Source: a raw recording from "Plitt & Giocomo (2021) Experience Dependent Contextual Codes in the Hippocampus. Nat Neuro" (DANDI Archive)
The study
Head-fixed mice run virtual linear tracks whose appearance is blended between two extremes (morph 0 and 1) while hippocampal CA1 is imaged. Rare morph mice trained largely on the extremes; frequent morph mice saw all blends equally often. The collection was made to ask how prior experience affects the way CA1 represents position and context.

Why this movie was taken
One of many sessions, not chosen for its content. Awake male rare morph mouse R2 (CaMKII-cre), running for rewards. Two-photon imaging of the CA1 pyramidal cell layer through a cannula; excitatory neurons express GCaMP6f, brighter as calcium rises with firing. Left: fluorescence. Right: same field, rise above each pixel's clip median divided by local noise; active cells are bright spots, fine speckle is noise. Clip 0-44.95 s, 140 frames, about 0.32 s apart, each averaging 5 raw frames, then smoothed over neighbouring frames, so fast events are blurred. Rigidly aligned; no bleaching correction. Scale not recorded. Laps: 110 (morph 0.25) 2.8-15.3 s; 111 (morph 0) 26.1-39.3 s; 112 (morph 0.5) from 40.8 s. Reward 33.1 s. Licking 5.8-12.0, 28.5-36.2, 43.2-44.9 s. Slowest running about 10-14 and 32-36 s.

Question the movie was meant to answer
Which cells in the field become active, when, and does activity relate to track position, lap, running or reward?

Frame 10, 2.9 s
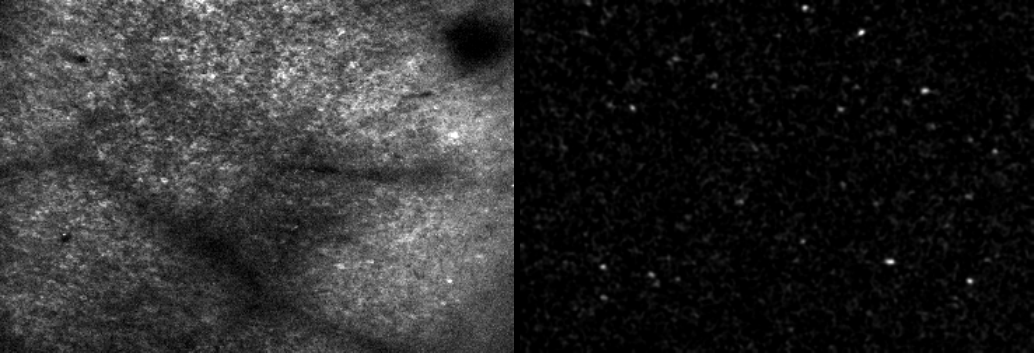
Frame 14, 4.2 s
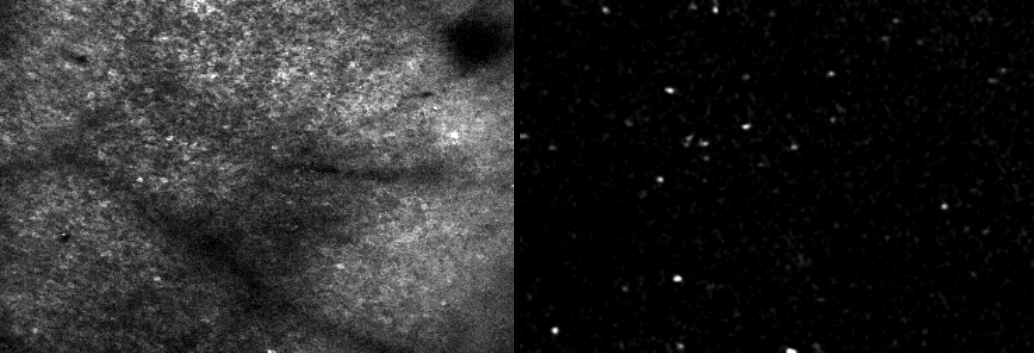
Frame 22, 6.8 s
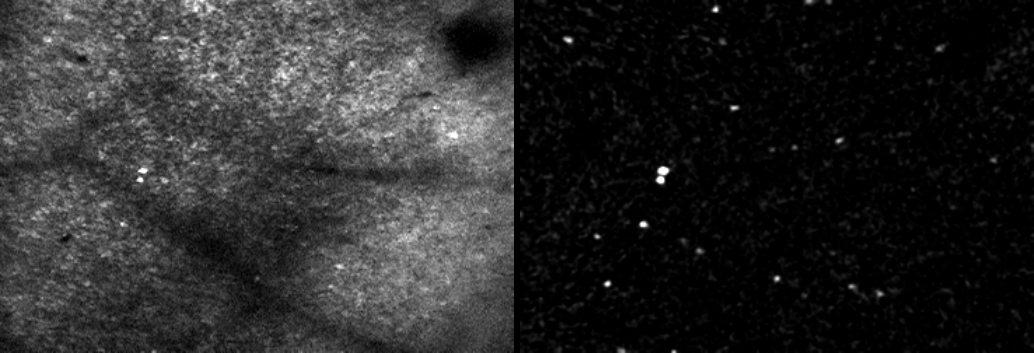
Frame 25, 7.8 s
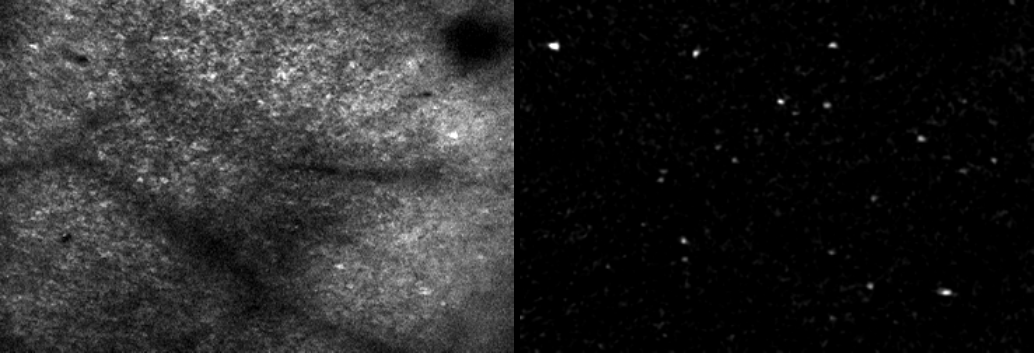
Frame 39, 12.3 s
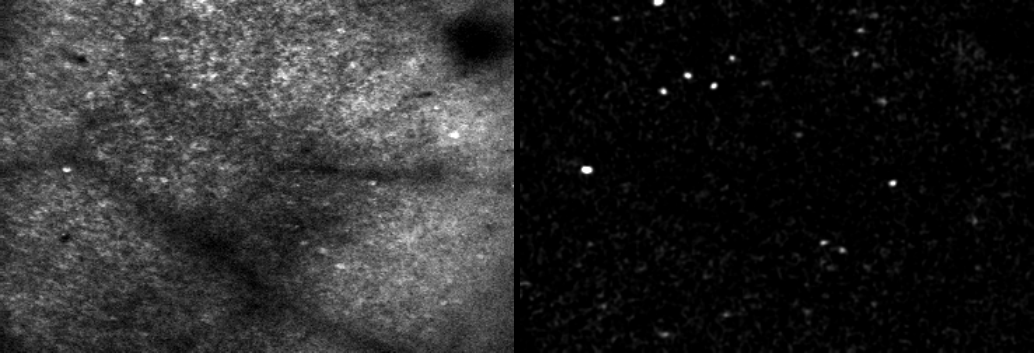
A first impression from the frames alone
A four-cell local constellation opens laps 110 and 111, and about half of it returns weakly on lap 112. Seen: at 2.9 s four weak-to-moderate spots lie in a fixed geometry in the close-up. The same four places light again at 26.5 s, about the same delay into the lap. In both laps one fades while another takes over (3.6-4.2 s and 26.8 s). At 41.1 s, 0.3 s into lap 112, spots reappear at two of the four places, weakly, while the other two stay dark. The notes stressed three scattered cells and near-complete replacement on lap 112. This group suggests that the start code is richer and that lap 112 may be partly remapped, with some start cells kept at lower rate. Inference: context-independent start cells may coexist with context-gated ones. One of the two retained cells is also bright at 38.5 s, late in lap 111, so it is not purely a start cell.

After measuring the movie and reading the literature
Track-start cell group is mostly replaced
Four neighbouring cells in a mouse's hippocampus did light up together at the start of two laps and two of them again near the start of a third, but across the whole view only 4 of 24 such lap-start cells came back on that third lap, so the group was mostly replaced rather than half kept.

The decisive test, rate maps of these cells over every lap of the session, cannot be run here; lap 112 is a single lap cut off after about four seconds. Within that limit the observation is real. Four cells in the lower-left of the field rise together at 2.9-3.2 s and again at 26.5 s, as the mouse enters laps 110 and 111. They show in the plain fluorescence (z 4.5 to 12.9), their centres agree across laps to 1.6 pixels, and alignment shifts are small. On lap 112 two are silent and two active.

The reading of it is partly right. The start code is richer than a few scattered cells: 24 regions open both laps against 5 expected, without spatial clustering, in line with published CA1 work. But 'half retained' does not hold. Only 4 of 24 return (interval 5-37%), at every threshold tried a small minority. Population similarity near the start is 0.70 between laps 110 and 111 and 0.03 for either with lap 112, rising to at most 0.20 further on.

Two measurements go against calling that remnant pure chance. Given how many cells are active at lap 112 start, 3.0 returns are expected (p=0.35); but compared with other moments in the clip, 4 is the highest count, found only at the lap 112 start. And of the four survivors two fall clearly in strength, although C and D do not. A small retained, partly weakened set is therefore possible. C begins before the lap starts and D's largest event is late in lap 111, so neither is a plain start cell.

The raw data are averaged over five frames, smoothed over neighbours and expressed against each pixel's clip median. That blurs timing by about 0.3 s and can hide weak cells, but cannot make the same 24 places recur at two lap starts 23 s apart. The excerpt matters more: three laps, chosen by the clip.

The cause of the switch is untested. Morph 0.5 is the obvious candidate, and remapping on virtual tracks is known, as are CA1 morph experiments; the source paper could not be opened. In other mice, R3 keeps 19 of 31 start cells from morph 0.5 to 0, while R1 lap 50 (0.25) shares only 1 with morph-0 lap 49 and 3 with morph-0 lap 51, at chance. Lap pairs with different preceding intervals never share above chance (0 of 4), like-interval pairs usually do (5 of 8 strongly, 2 nominally), but only two laps carry this and F2 fits poorly, so it is a lead only.

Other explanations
1. A small set of context-independent start cells coexists with gated ones (first reader). For: 4 of 24 is the clip maximum outside laps 110/111, at lap 112 start; R3 keeps 19 of 31 across morph 0.5 and 0. Against: p=0.35 against unrelated cells; C starts before the lap and D fires more strongly late in lap 111. About 0.35 for a small set in this clip; below 0.05 for half.
2. Same cells at lower rate. For: 2 of the 4 survivors fall clearly on lap 112, (320,109) 198/215/58 and (190,178) 96/134/53. Against: C unchanged 131/113/132, D between its two earlier values 63/172/91. About 0.15 for some cells; not a rule.
3. Replacement follows lap history (short interval after a rewarded lap, long interval otherwise) rather than morph. For: 0 of 4 lap pairs with different intervals exceed chance; 5 of 8 with like intervals do strongly and 2 of 8 nominally. Against: those 4 pairs rest on just two laps (112 and R1 50); the long intervals before laps 110 and 49 are only known to be at least 2.8 s; F2 is weak (one like-interval, like-morph pair at chance). About 0.15 as a contributor.
4. Noise, motion, focus or brightness artefact: checks against. Below 0.02.
5. Anatomical microcluster: a check against. Below 0.05.

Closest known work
Nearest opened: PMC10120768 (passages): two-photon imaging of CA1/retrosplenial cortex on virtual tracks; global and rate remapping depending on degree of change; population-vector comparison by position. Same: ensemble replacement on virtual tracks. Differs: no interleaved blended tracks seen in the passages read. Left as new: nothing established; only the untested lap-history lead.
PMC9065029 (passages): CA1 geometric morph paradigm, freely moving mice, partially correlated maps; cites the source paper. Differs: one shape per day.
PMC12933062 (passages): no anatomical clustering of CA1 place cells; agrees with a check. Differs: open arena.
PMC9452297 (opened only to look for the source citation; no match).
PMC8893323: source paper, not readable.
PMC13092332 (abstract only): RSC and CA1 global remapping on virtual tracks.

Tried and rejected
Motion, focus and brightness artefact. Different cells at the same place (centroids agree within 1.6 px). Spatial clustering (none). 'Half retained' (rejected at 4 of 24). A general drop in rate (2 of 4 survivors lower, 2 not). Purely morph-based account not settled. F3 gave too few events. Literature on the lap-history idea not found: one search on trial outcome and intervals returned nothing close and a second was refused because the limit was reached. Not run because data are absent: rate maps over all session laps.

